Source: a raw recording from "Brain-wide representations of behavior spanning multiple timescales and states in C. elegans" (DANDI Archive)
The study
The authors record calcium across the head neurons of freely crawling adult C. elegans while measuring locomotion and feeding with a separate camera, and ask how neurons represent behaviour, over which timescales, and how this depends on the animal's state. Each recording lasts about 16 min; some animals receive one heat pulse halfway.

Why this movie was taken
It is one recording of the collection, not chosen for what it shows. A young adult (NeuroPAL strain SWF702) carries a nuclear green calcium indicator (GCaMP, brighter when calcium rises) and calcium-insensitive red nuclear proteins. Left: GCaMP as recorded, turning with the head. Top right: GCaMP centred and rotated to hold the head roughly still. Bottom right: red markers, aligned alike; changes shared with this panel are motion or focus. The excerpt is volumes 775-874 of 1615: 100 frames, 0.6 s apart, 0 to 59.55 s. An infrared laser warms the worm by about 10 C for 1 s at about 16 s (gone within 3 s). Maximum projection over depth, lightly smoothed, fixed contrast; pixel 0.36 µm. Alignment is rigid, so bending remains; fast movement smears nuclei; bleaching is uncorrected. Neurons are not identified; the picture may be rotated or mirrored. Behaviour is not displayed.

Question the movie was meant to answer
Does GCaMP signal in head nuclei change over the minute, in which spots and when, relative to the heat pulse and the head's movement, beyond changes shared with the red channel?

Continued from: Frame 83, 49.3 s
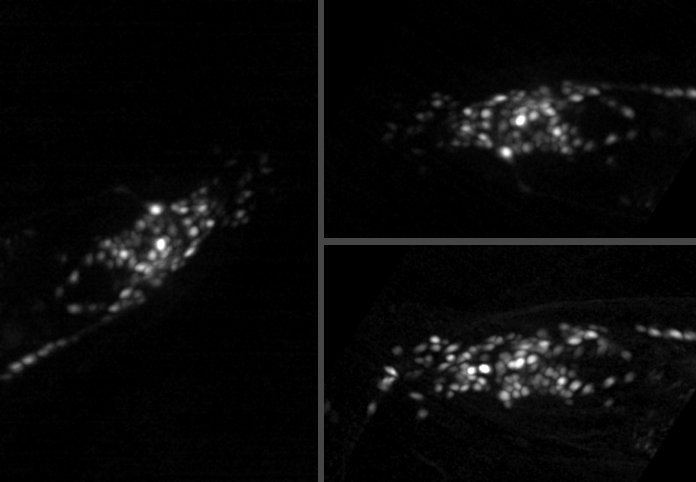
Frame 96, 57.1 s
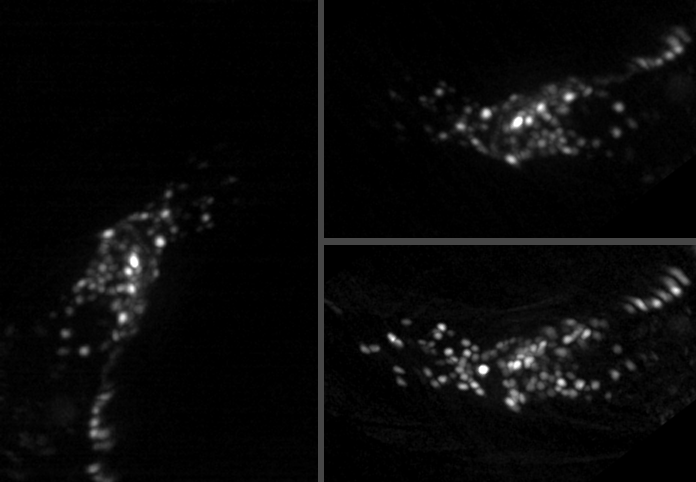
The worm switches from forward crawling to another reversal, which the behaviour record starts at 52.3 s. It makes a dorsal bend at 50.5 s and eases it by 51.7 s. The cord is slightly convex at 52.9 s, as nuclei stretch lengthwise with the onset of backing, but concave by 55.9 s. By 57.1 s a ventral kink has formed behind the ganglia, with cord nuclei smeared across the body as the neck sweeps sideways. A bend appearing behind the head first is expected in backing, as near 39 s.

The dorsal-edge GCaMP nucleus is at its brightest at 50.5 s, stays bright for about 2 s into the reversal, and is clearly dimmer by 55.9–57.1 s, while red nuclei there stay strong, so its calcium probably falls. Meanwhile the posterior neuron beside the cord rises again and stands out from 54.7 s, and the cord-side nucleus ahead of the ring from about 55.3 s, without comparable red rises.

The posterior neuron was also high in the two earlier reversals since the heat, so it probably follows backing more than bend. The cord-side nucleus instead rises late in reversals and stays high into the turn and forward run that follow. Recurrence about 40 s after the heat shows that fresh warming is not needed, but pumping is still absent, so the worm may remain in a changed state. GCaMP arcs around the ring gap reappear, consistent with neurites.

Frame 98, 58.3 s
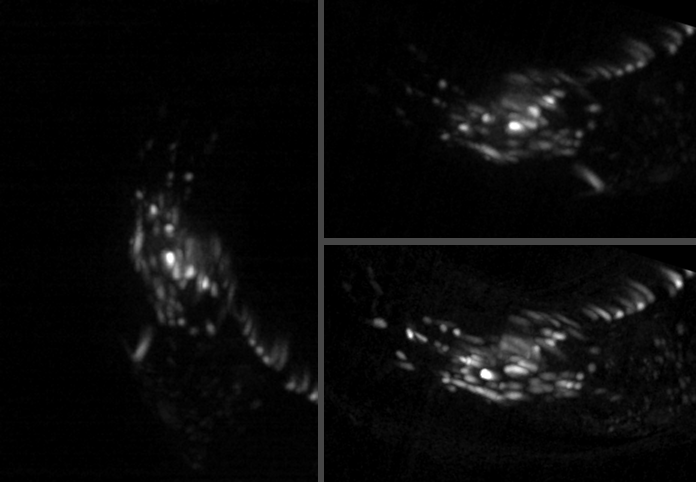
The worm backs further, its head falling into line with the path its neck has just occupied. The ventral bend persists, but head and neck rotate together. By 57.7–58.3 s the head has taken on roughly the heading the neck held at 57.1 s, its nose swinging toward the convex dorsal side. That is the opposite sense to the ventral turn near 42 s. A body following its track backward would do this, the lengthwise smearing of ganglion nuclei by 58.3 s fits fast travel, and the behaviour record gives 0.07 mm/s backward.

The posterior GCaMP neuron beside the cord stays prominent in both frames, supporting its link to the reversal state. The cord-side nucleus ahead of the ring looks less dominant, but overlap and smearing prevent a calcium reading.

A compact GCaMP structure brightens dorsally behind the ganglia at 57.7 s and smears at 58.3 s, with hardly any red signal. Only a faint spot lay in this region earlier, so the signal jumps roughly tenfold within one volume. It may be a GCaMP-rich cell or process moving fully into view, or a fast calcium rise; activation cannot be established.

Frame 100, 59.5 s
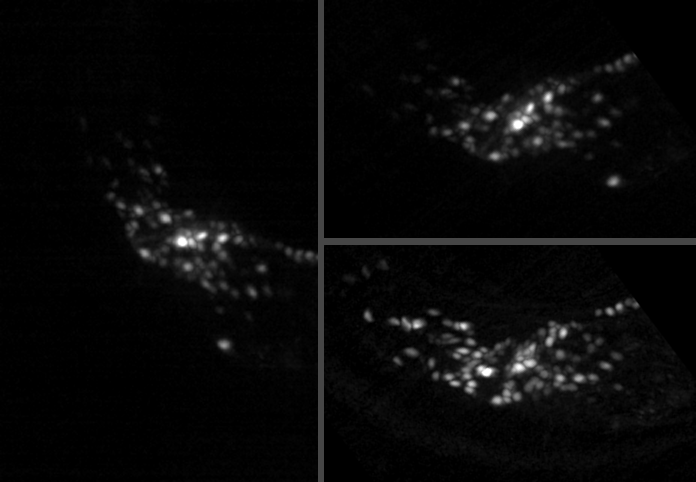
The worm, still backing in its behaviour record, passes its ventral bend forward from neck to head. At 58.3 s the bend lay behind the ganglia; by 59.5 s it sits near the nerve ring. The ganglia have rotated toward the neck's former heading, while the nose still points roughly where the ganglia did, as in a body retracing its track. Nuclei regain round shapes, so movement slows.

The posterior GCaMP neuron beside the cord and a deeper neighbour stay prominent, consistent with reversal-linked activity, though nearby red nuclei are also bright. The dorsal ring-edge nucleus stands out in both channels, so a calcium rise is not established. The dorsal GCaMP structure rounds up as motion eases, favouring a cell body or nucleus over a process; lacking a clear red partner, its identity remains unknown.

Overall, this minute supports selective calcium changes recurring with backing, turning and forward crawling. The pulse also brought a brief head-wide GCaMP dip, probably the indicator warming, then a reversal and a loss of pumping that lasted to the end. One pulse in one worm cannot show that heat caused the later reversals.

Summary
In the head ganglia, sensory neurons and interneurons select crawling, reversal or turning, and motor neurons bend the head. Nuclear GCaMP reports their calcium with some smoothing and delay. Direction and feeding below come from the behaviour record.

Before the heat, the worm hardly travelled, pumped about three times a second and swung its head dorsoventrally about every second or two; it reversed briefly at 12.0–15.1 s. At the pulse the head smeared (16.2–16.8 s), the worm backed from 16.8 to 27.1 s, and pumping stopped from 18 s to the end. A deep ventral bend (28–29.5 s) and forward crawling followed, as in the reverse-turn-forward heat escape (PMC7100941). A posterior neuron beside the ventral cord rose from 18.6 s, reached the display ceiling at 22.3–28.3 s, then declined slowly.

The worm backed again at 36.1–40.3 s, turned ventrally (41–43 s) and crawled forward, bends passing from head to neck. The posterior neuron rose again, peaking near 41 s, and a dorsal-edge nucleus brightened during the forward run. Backing resumed at 52.3 s; the posterior neuron rose once more as the dorsal-edge nucleus dimmed.

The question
Yes, in two ways. Head-wide, GCaMP fell to roughly two thirds relative to red at 16.8 s and recovered in 3–4 s. Two other heated worms dipped in the same volume and two unheated worms did not; probably the indicator dimmed as it warmed.

Selectively, a few nuclei changed without matching red changes. The posterior neuron was high at 18.6–33, 38.5–43 and 54.7–59.5 s. The dorsal-edge nucleus was bright from 44.5 to about 54 s, then dimmer. The cord-side nucleus ahead of the ring was bright at 25–33, 38–40, 42–47 and 55–57 s, typically late in reversals and into the turn and forward run.

These changes fit locomotor state better than momentary bend. The posterior rise recurred without fresh heat, but none was seen in the reversal before it; a lasting post-heat state could contribute. One pulse cannot establish cause. Overlap, smearing and display saturation, which hides changes in the central nucleus after about 23 s, limit this.

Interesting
1. The posterior neuron and dorsal-edge nucleus roughly alternate, possibly as reversal- and forward-linked cells. AIB is a guess for the first: strong, sustained AIB calcium accompanies long reversals and feeding suppression (PMC6193023). RID, more active in forward movement (PMC5120884), or RME are guesses for the second. Confidence is moderate for alternation, low for identity. Track GCaMP/red ratios, identify the cells with NeuroPAL colours, and align them with velocity and pumping across worms.

2. A compact GCaMP-rich object lies dorsally behind the ganglia at 57.7–59.5 s without a clear red partner. Only a faint spot is seen there earlier, and brightness jumps about tenfold within 0.6 s. It could be a cell moving into view, a fast calcium rise or a non-neuronal cell. Confidence is low. Inspect individual planes and image worms without GCaMP.

3. GCaMP threads outline the presumed nerve ring and reach the cord (38.5, 47.5 s), so some indicator probably lies in neurites. Confidence is moderate. This could contaminate nuclear signals; test with a strictly nuclear indicator or a neurite marker.

